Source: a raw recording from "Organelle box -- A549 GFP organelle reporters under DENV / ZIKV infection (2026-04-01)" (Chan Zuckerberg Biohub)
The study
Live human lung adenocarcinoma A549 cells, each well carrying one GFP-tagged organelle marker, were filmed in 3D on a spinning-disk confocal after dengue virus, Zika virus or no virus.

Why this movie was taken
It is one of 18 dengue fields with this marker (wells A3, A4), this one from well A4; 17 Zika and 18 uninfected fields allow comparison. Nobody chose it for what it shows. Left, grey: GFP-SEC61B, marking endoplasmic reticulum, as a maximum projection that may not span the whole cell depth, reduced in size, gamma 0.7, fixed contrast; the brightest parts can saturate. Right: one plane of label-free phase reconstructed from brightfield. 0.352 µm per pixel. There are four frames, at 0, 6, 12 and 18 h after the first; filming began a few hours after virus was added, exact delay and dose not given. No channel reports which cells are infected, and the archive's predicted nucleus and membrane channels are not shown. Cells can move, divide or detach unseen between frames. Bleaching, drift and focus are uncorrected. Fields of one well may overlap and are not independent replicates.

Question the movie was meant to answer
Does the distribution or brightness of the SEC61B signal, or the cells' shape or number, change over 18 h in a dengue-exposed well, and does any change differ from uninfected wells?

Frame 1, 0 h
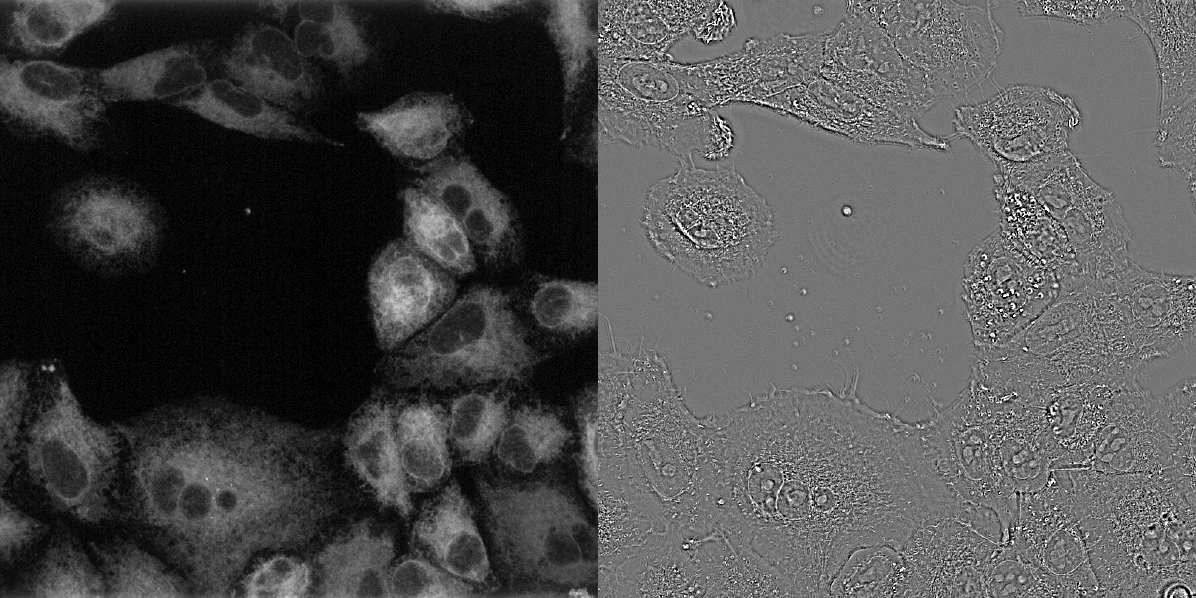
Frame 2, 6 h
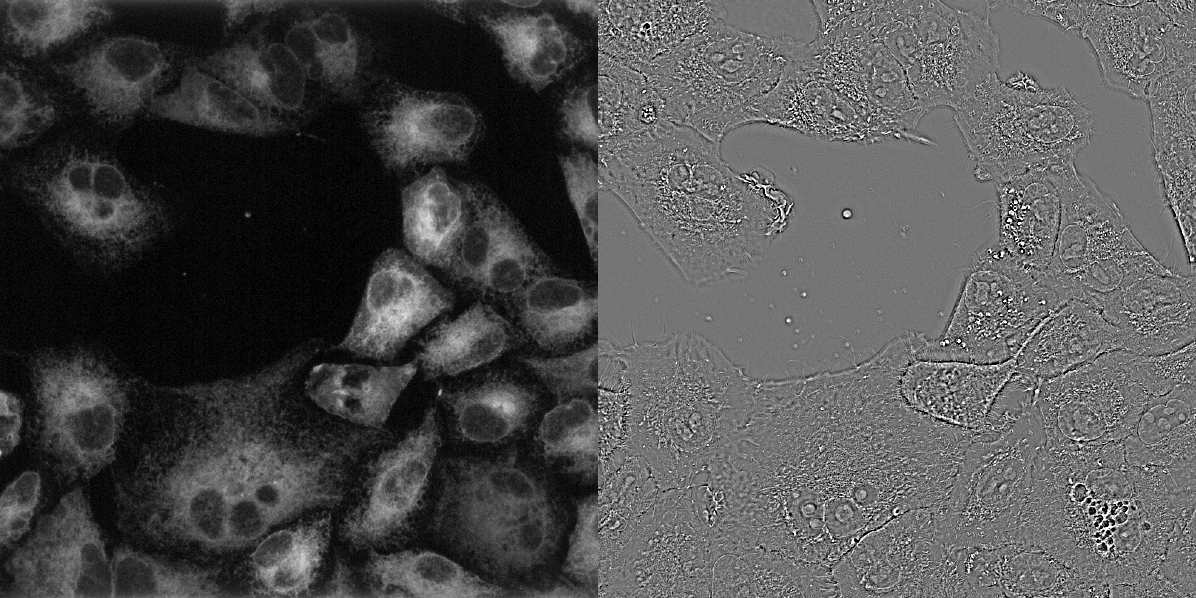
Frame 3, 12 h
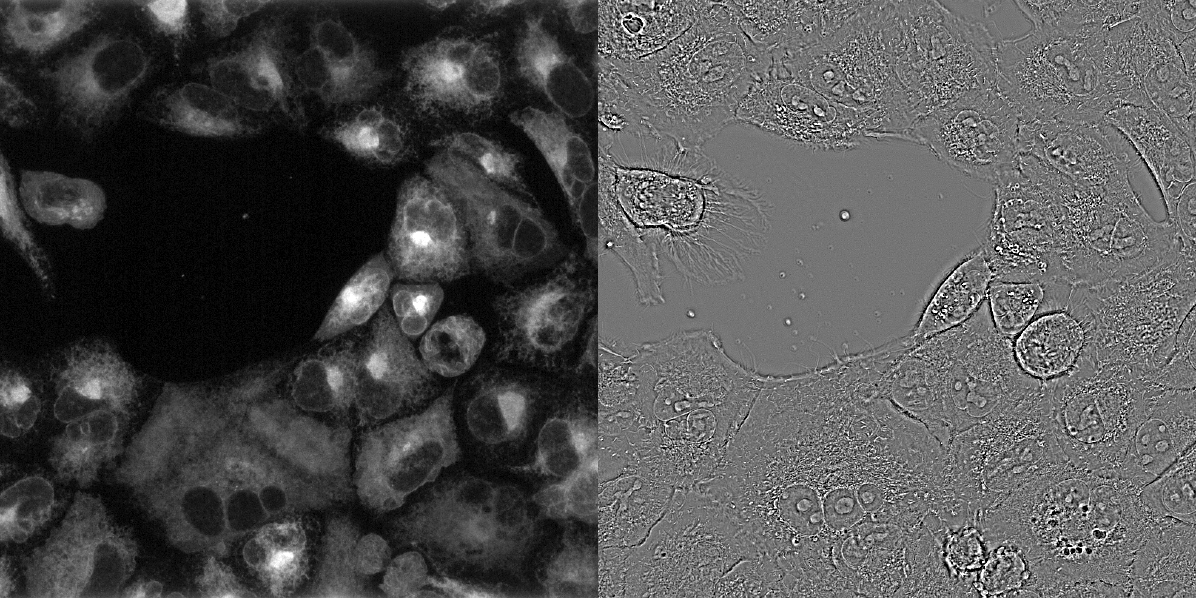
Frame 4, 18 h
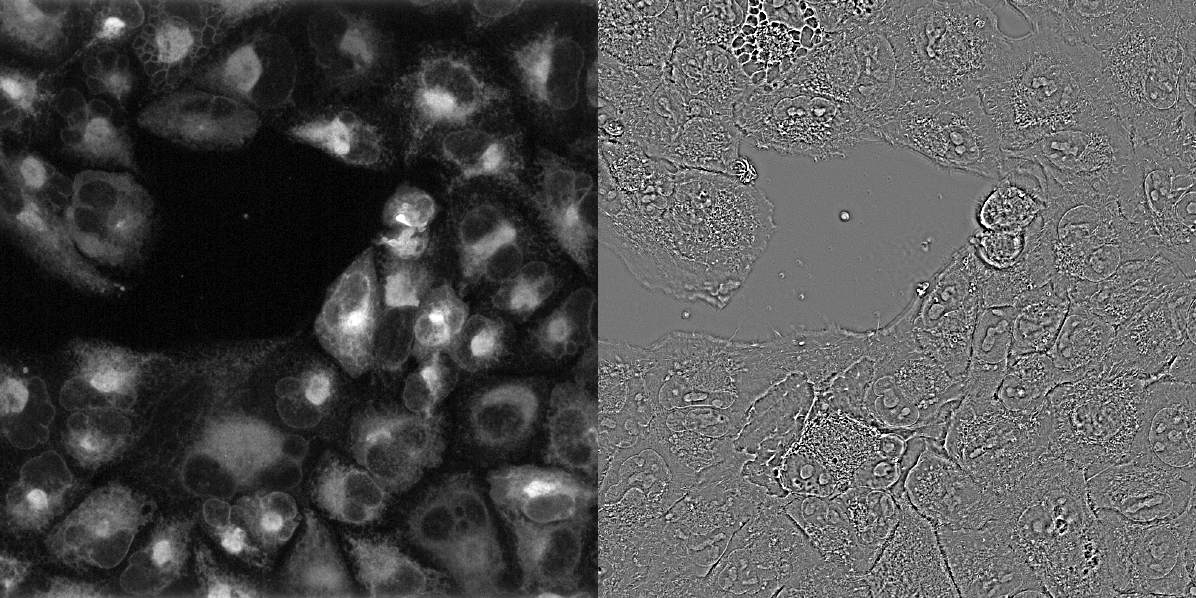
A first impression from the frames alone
Nuclei sharing one cytoplasm are pushed or drawn apart as an ER mass appears between them. At 12 h the binucleate cell has two nuclei pressed together with only a small dense spot to one side, and the giant cell has its nuclei in a row. At 18 h a thick SEC61B bar lies between the two nuclei and a large mass lies between the giant cell's nuclei. The same relation in two cells suggests that the growing mass displaces nuclei mechanically, or that both follow a shared microtubule centre. It could offer a natural assay of whether the compartment exerts force on nuclei. Direction of cause is a guess, and identity across 6 h is probable rather than certain.

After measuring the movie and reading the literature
Virus-linked ER mass between nuclei; pushing unproven
In two cells of one dengue-exposed field, touching nuclei were apart 6 h later with a dense endoplasmic reticulum mass between them, but in one of the two the nuclear centres had already been about as far apart at 6 h with no mass, so whether the mass pushes nuclei or fills a gap is untested.

What cannot be tested comes first. No frame lies between 12 and 18 h, and no channel shows infection, centrosome or force, so cause is open.

The observation is real in two of two named cells. In the binucleate cell, nuclei share a wall at 12 h with a small SEC61B spot to one side; at 18 h a thick bar lies between them. In the giant cell, three nuclei in a row become one large nucleus parted from the other two by a broad mass, also a granular block in phase. Edge gaps go from 1.1 to 5.5 µm and from 1.4 to 9.2 µm, stable to shifted seeds. Projection could misplace the mass in height, but a single phase plane shows the same lateral separation.

The first reader compared only the last two frames. The binucleate cell's centres were 11.9, 15.5, 9.4 and 15.8 µm apart at 0, 6, 12 and 18 h, so similar spacing existed at 6 h with only ordinary ER between. That meets the reader's refutation condition for one of two cells, with two reservations: the edge gap at 6 h was smaller (3.4 against 5.5 µm), and 6-12 h identity is probable, not certain. The giant cell's 12.3 µm step is larger than any mass-free step measured and still favours displacement.

Controls are mixed. Two of two tracked uninfected multinucleate cells hold nuclei apart without a mass (gaps up to 8.3 µm), with centre distances changing by up to about 5 µm, but their gaps mostly closed and none opened from contact. In one dengue cell in another well the nuclei kept a 1.1-1.4 µm gap throughout, with faint condensed ER beside them.

The mass itself goes with dengue exposure: four of four dengue fields and none of two controls, with p99/median rising over 18 h only in dengue fields; a fixed-threshold area did not discriminate.

My explanation is a flavivirus-type ER compartment gathering among nuclei and moulding the space there. Published work describes a Zika viroplasm beside a bean-shaped nucleus and a similar one in dengue, and clustering at the microtubule centre in Zika-infected A549 cells, against another live study reporting microtubule independence. What is left as new is two cells in which the mass lies between separated nuclei. That is a modest extension, not a demonstrated mechanism. Imaging every few minutes with nuclear and centrosome markers, alongside uninfected multinucleate cells, would settle the order.

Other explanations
1. The growing mass wedges nuclei apart (about 28%). For: 2 of 2 named cells part as the mass appears; the giant cell's gap goes 1.4 to 9.2 µm and facing edges are moulded. Against: 1 of those 2 had similar centre spacing with no mass at 6 h. In DENV1_1, 1 of 1 tracked binucleate cell kept its gap at 1.1-1.4 µm from 0 to 18 h with condensed ER to the side, a weak counterexample because its mass is faint and not between nuclei.
2. Ordinary nuclear movement or cell-shape change, mass incidental (about 10%). For: 2 of 2 tracked uninfected cells hold nuclei apart with ordinary ER between: gaps 8.3, 6.4, 2.2 µm at 6, 12, 18 h, and 6.9, 3.4, 4.0 µm at 0, 6, 12 h. Against: these gaps mostly closed; largest centre change was about 5 µm, none reached 12 µm.
3. Mistaken identity, overlap or projection (about 2%). A maximum projection could superpose a mass lying above or below the gap and hides nuclei at different heights. It is unlikely to create the lateral distance: the single phase plane shows the nuclei apart in both cells and, in the giant cell, a granular block between them. No averaging is involved; 6 h sampling is what hides the order.

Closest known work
Nearest opened: PMC8699624 (passages read). Zika gathers ER into one viroplasm beside the nucleus with the centrosome closely associated, and the nucleus is typically bent into a concave bean shape; DENV-2 forms a similar toroidal viroplasm, apparently more slowly. Same: ER mass and moulded nucleus. Left as new: two examples of the mass lying between separated nuclei of one multinucleate cell; spacing is not discussed in the passages read.
PMC13288479 (passages read): in A549 cells, Zika and West Nile replication vesicles and modified ER cluster at the microtubule-organising centre; microtubule depolymerisation or HDAC6 knockdown inhibits this. Not dengue.
PMC10754076 (passages read): live flavivirus ER clusters merge and converge beside the nucleus, independent of microtubules, which conflicts with the previous paper.
PMC13517270 (passages read): Zika compartment assembles around the centrosome; NS3 alone makes a similar one.
PMC3447744 (opening only): cytomegalovirus kidney-shaped nucleus around an assembly compartment.
PMC9640912 (opening only): live ER reporter in dengue infection.

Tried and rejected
Area above a fixed SEC61B threshold did not separate dengue from controls. A count of mass-between versus mass-beside was abandoned: A549 nuclei are often lobed, controls included. Outlines are imperfect in some frames (giant 0 h nuclei overlap, uninfected1_0 12 h covers two lobes, uninfected2_2 nuclei clip the field edge). I first wrote that the 6 h outline error lowered the binucleate distance; it is on the far side and may raise it, so hand centres are given. Searches on multinucleate spacing and viral syncytia gave no direct match in titles or openings.

